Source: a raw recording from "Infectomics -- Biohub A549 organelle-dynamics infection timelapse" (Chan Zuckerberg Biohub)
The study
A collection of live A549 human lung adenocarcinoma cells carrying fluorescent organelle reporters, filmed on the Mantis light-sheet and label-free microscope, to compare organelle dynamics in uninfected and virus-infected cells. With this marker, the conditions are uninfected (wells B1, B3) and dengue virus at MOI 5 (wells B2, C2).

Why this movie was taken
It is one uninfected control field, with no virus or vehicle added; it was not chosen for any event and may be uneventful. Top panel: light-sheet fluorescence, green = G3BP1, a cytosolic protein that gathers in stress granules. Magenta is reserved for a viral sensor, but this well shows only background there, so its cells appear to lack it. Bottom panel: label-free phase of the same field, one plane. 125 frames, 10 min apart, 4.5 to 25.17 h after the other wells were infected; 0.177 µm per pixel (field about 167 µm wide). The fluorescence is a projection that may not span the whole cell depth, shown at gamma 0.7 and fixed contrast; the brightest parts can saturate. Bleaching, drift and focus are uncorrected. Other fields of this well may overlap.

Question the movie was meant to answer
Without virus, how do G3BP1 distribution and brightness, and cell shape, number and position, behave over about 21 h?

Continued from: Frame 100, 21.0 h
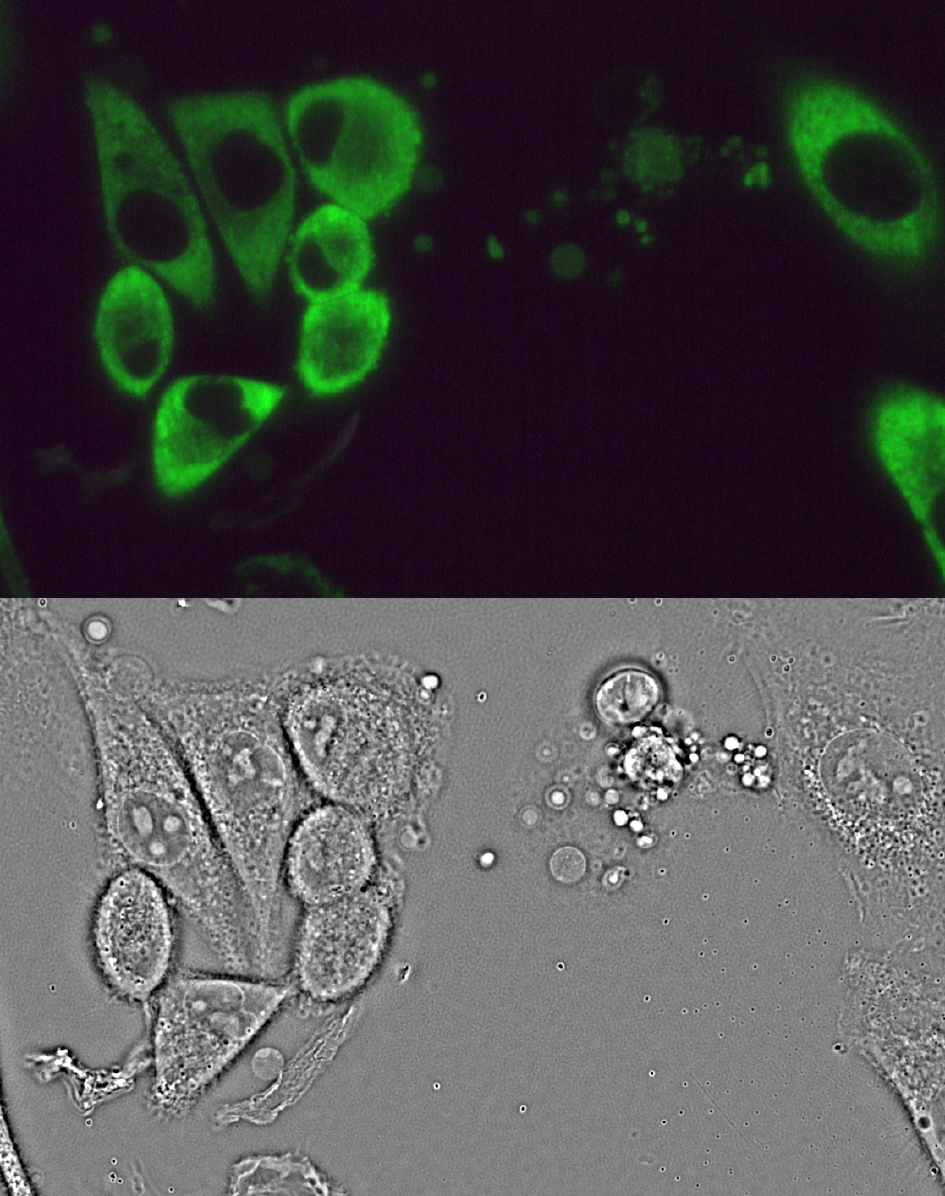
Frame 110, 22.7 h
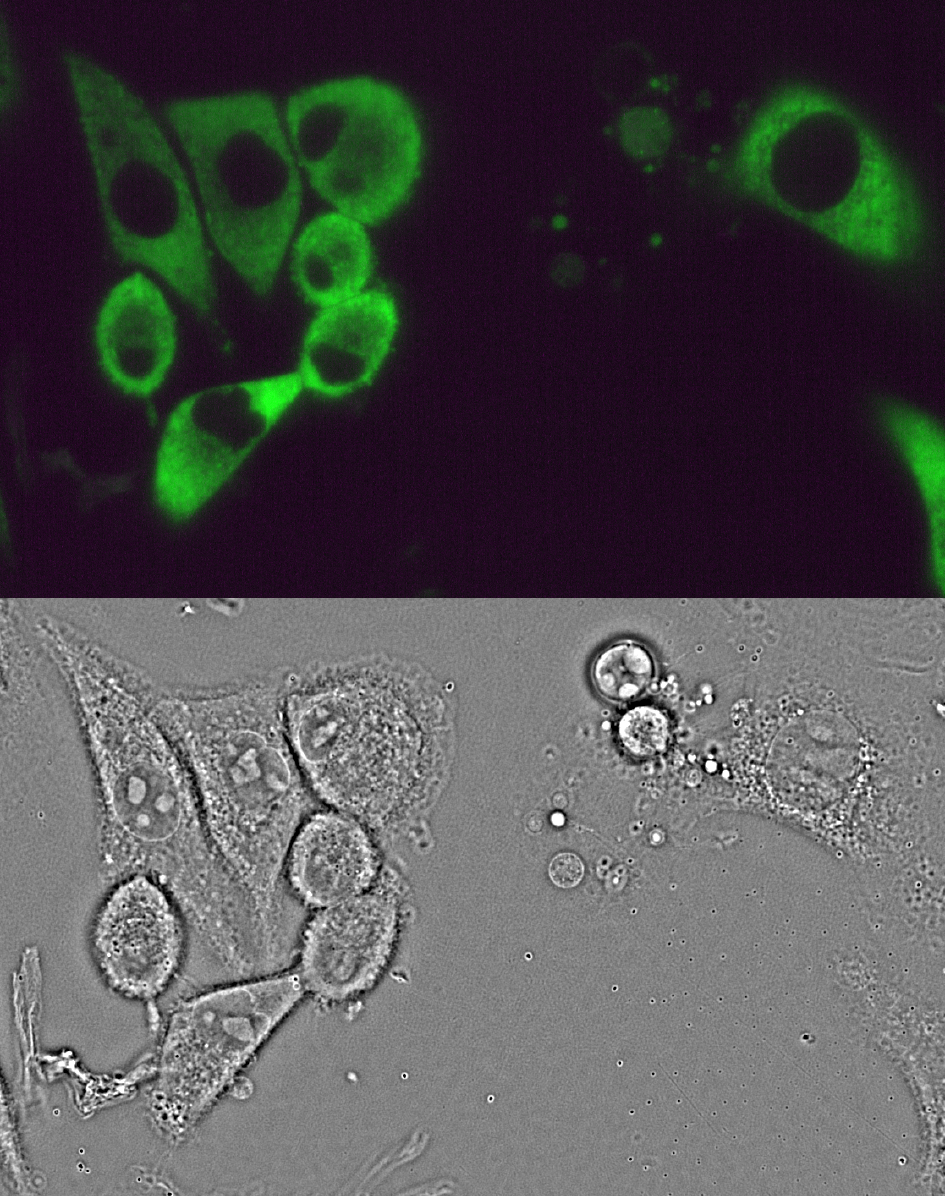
The surviving spread cell migrates into the space left by its dead neighbour, leading with its lamella. Phase shows a smooth, arched margin reaching toward the debris by 21.3 h, but the nucleus and G3BP1-rich body follow mainly from 21.8 h, moving roughly 10 µm by 22.7 h. This order fits actin-driven protrusion and adhesion, then contraction pulling the cell body forward. Lost contact inhibition could free it to move; its front touches fragments, but engulfment is not shown.

The corpse's core rounds into a compact, granular sphere that still holds weak G3BP1 with a few brighter specks, so some protein is trapped in it while the surrounding fragments thin out by leakage and dispersal. The large vacuolated body beside it keeps G3BP1 only at its rim, as expected of a swollen remnant that has lost its cytosol. It vanishes from view at 21.8 h and is back by 22.0 h, so it is only loosely attached or shifts in depth.

The lower right sister re-contacts the lower twin by about 21.5 h and keeps that junction to 22.7 h, so the earlier break was temporary. The twin's G3BP1-poor compartment, probably its nucleus, is clear from 21.7 h, while the left sister stays rounded. Nearby death triggers no visible stress granules.

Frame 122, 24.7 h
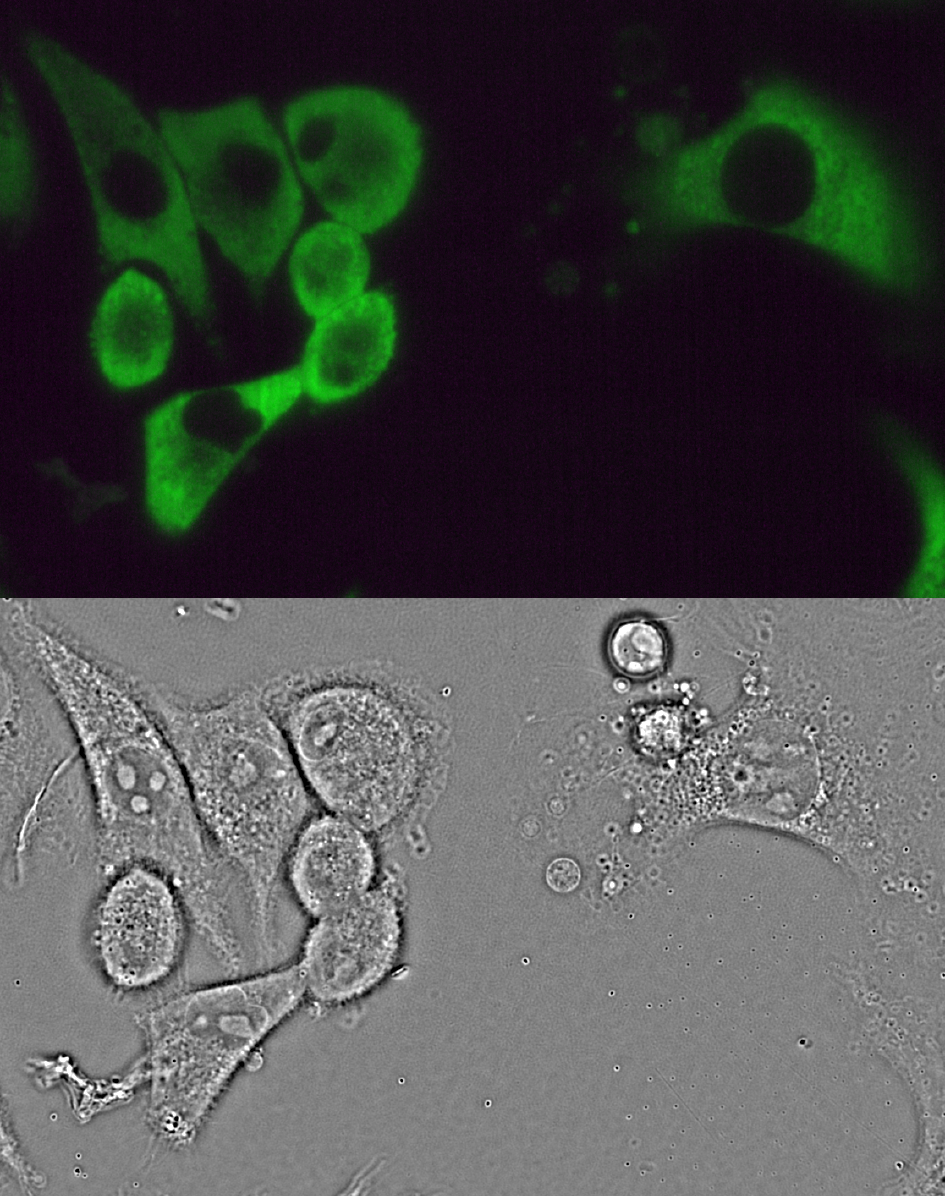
The surviving spread cell keeps moving into its dead neighbour's space, and its body reaches the debris. Its nucleus advances about 8 µm, mostly after 24.0 h, while the margin behind the front deepens into a concave arc, as expected when contractile actin spans firm adhesions. The vesicle-rich cytoplasm now meets the corpse's core, but no uptake is shown. The core shrinks and its G3BP1 and fragments keep fading, and the vacuolated body separates from it.

The contact between the lower right sister and the lower twin breaks again: their G3BP1-rich bodies are apart from 22.8 h and rejoin by about 23.7 h, although thin cytoplasm may have bridged them. The sister then acquires a corner and a concave upper edge, probably as new adhesions bear tension. The leftmost cell lengthens outward from about 23.3 h, and a neighbour spreads toward it by 24.7 h.

The G3BP1-poor nuclei of the thick cells fade together, favouring a depth shift over mitosis. No cell divides, and no stress granules form.

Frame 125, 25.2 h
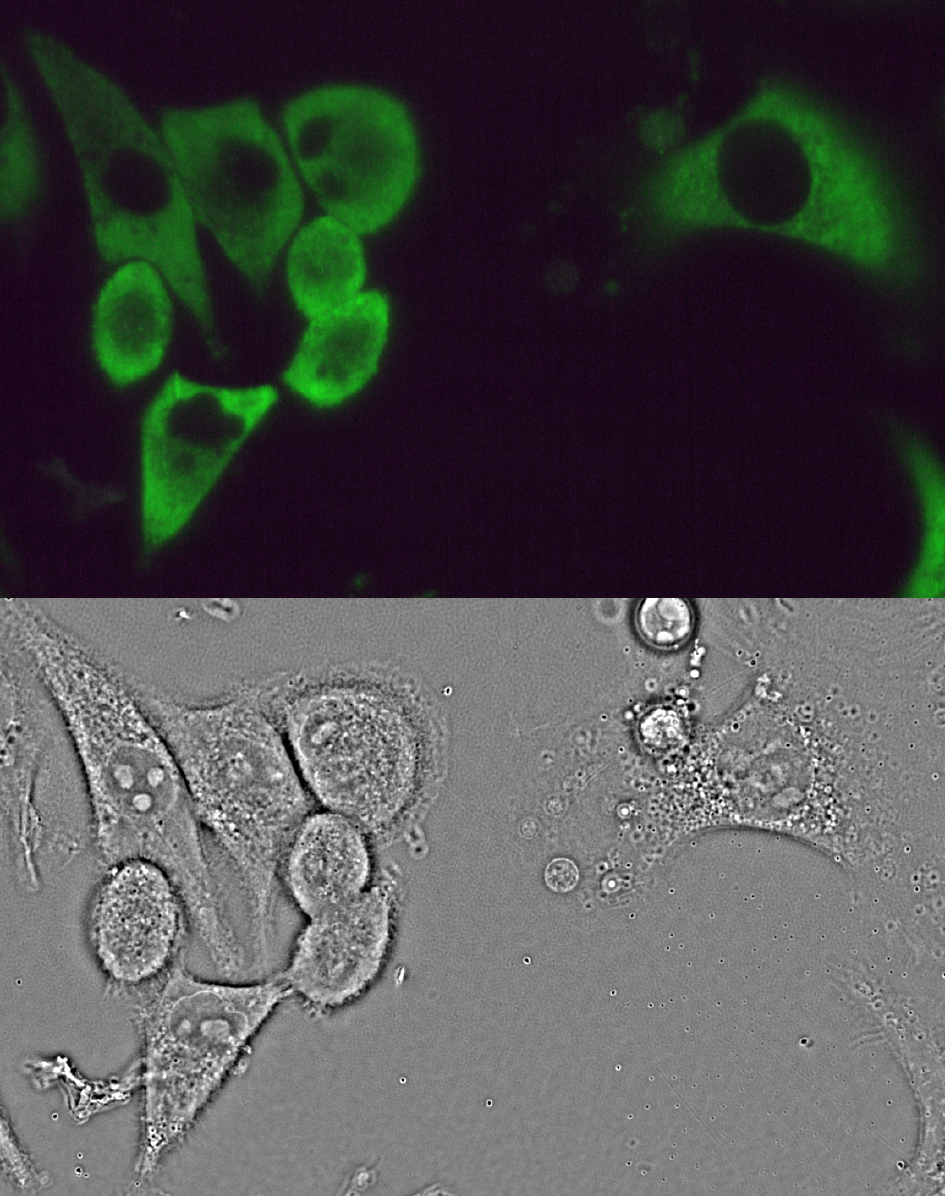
The lower right sister is pulling its cytoplasm away from the lower twin, probably because contraction across its few adhesions outweighs this recurrently unstable contact. Its lower end sharpens to a point by 24.8 h, and its G3BP1-rich arm stays joined to the twin through 25.0 h. By 25.2 h the arm has drawn back about 2 µm, while phase still shows their margins almost touching, so a thin attachment may remain. A second corner now points toward the left sister, with thin cytoplasm between them, and the upper edge stays concave.

The leftmost cell's neighbour withdraws its new lamella by 25.2 h. In the upper right cell, a small second G3BP1-poor compartment, faintly visible on and off since about 22 h, is sharper from 24.8 h. It could be part of a second nucleus lying mostly outside the imaged depth, though a vacuole would look the same. The spread cell largely pauses beside the corpse, as the loose vacuolated body drifts farther off.

Across the recording, three divisions and one death occur in this uninfected field without sustained stress granules. G3BP1 stays cytosolic in interphase, so shape, depth and mitosis account for much of its visible variation, on top of a slow overall dimming.

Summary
These A549 cells behave as a small adhesive epithelial island beside flatter, more solitary cells. G3BP1 stays dispersed in the cytoplasm, ready in principle to condense with mRNA released by stalled translation, but no sustained stress granules form. From 4.5 to 11.3 h the island cells remodel their margins, and a gap opens among them under apparent tension while neighbours probe and withdraw; the upper spread cell crawls about 16 µm away by 10 h, then settles. Three island cells then enter mitosis, at about 12.0, 13.3 and 16.7 h. Each time G3BP1 enters the former nuclear space as the envelope breaks down, and is excluded again as daughter nuclei re-form. The first division appears to fail late, leaving a probably binucleate cell; the others yield two separate pairs. The spread cell nearer the island rounds up at 19.7 h and then blebs and fragments, probably by apoptosis followed by membrane failure. Its neighbour moves into the space from 21.3 h. By 25.2 h the island has seven cell bodies instead of five.

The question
The movie answers this partly. G3BP1 distribution is clear for this field: cytosolic in interphase (4.5, 10.0, 25.2 h), cell-wide in mitosis (12.0, 13.3, 16.7 h), with only a few transient specks. The same spot count that stays low here rises several-fold per cell area in an infected field from about 14.5 h. Cell shape, number and position are also clear: the island stays in place and grows from five to seven bodies (4.5 versus 25.2 h), while one spread cell dies and its neighbour moves (19.7–24.7 h). Brightness falls by about 39% overall. Three other uninfected fields, two from the same well, fall by 31–39%, which points to bleaching or another shared imaging change more than to protein loss in particular cells; a common biological decline cannot be excluded. One field cannot give baseline rates, and 10-minute sampling could miss brief granules.

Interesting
1. The first division may have regressed. Two bodies separated by a border at 14.5 h become one smooth body by 15.2 h, and by 16.7 h its two nuclei, each with nucleoli, have moved apart within continuous cytoplasm. This could generate polyploid cells. I am fairly confident, though overlap could hide a border. A membrane marker with a DNA dye in full-depth stacks would test it.

2. Sisters re-spread unequally. The left sister is still rounded at 25.2 h, over 11 h after division, while the right sister starts to spread at 14.2 h and is flat enough by about 16 h for phase to outline its nucleus. Unequal adhesion, inherited attachments or crowding could cause this. The difference is clear, the cause a guess. Paxillin and actin imaging on micropatterns would separate these explanations.

3. The surviving spread cell turns toward the island only after its neighbour dies. It had crawled the other way until about 10 h and then moved little, but it covers roughly 20 µm toward the corpse after 21.7 h. Released contact inhibition or signals from the corpse could drive this, but one case may be coincidence, since the cell was already capable of moving. Laser-ablating single cells, with and without inhibiting apoptotic signals, and tracking their neighbours would test it.

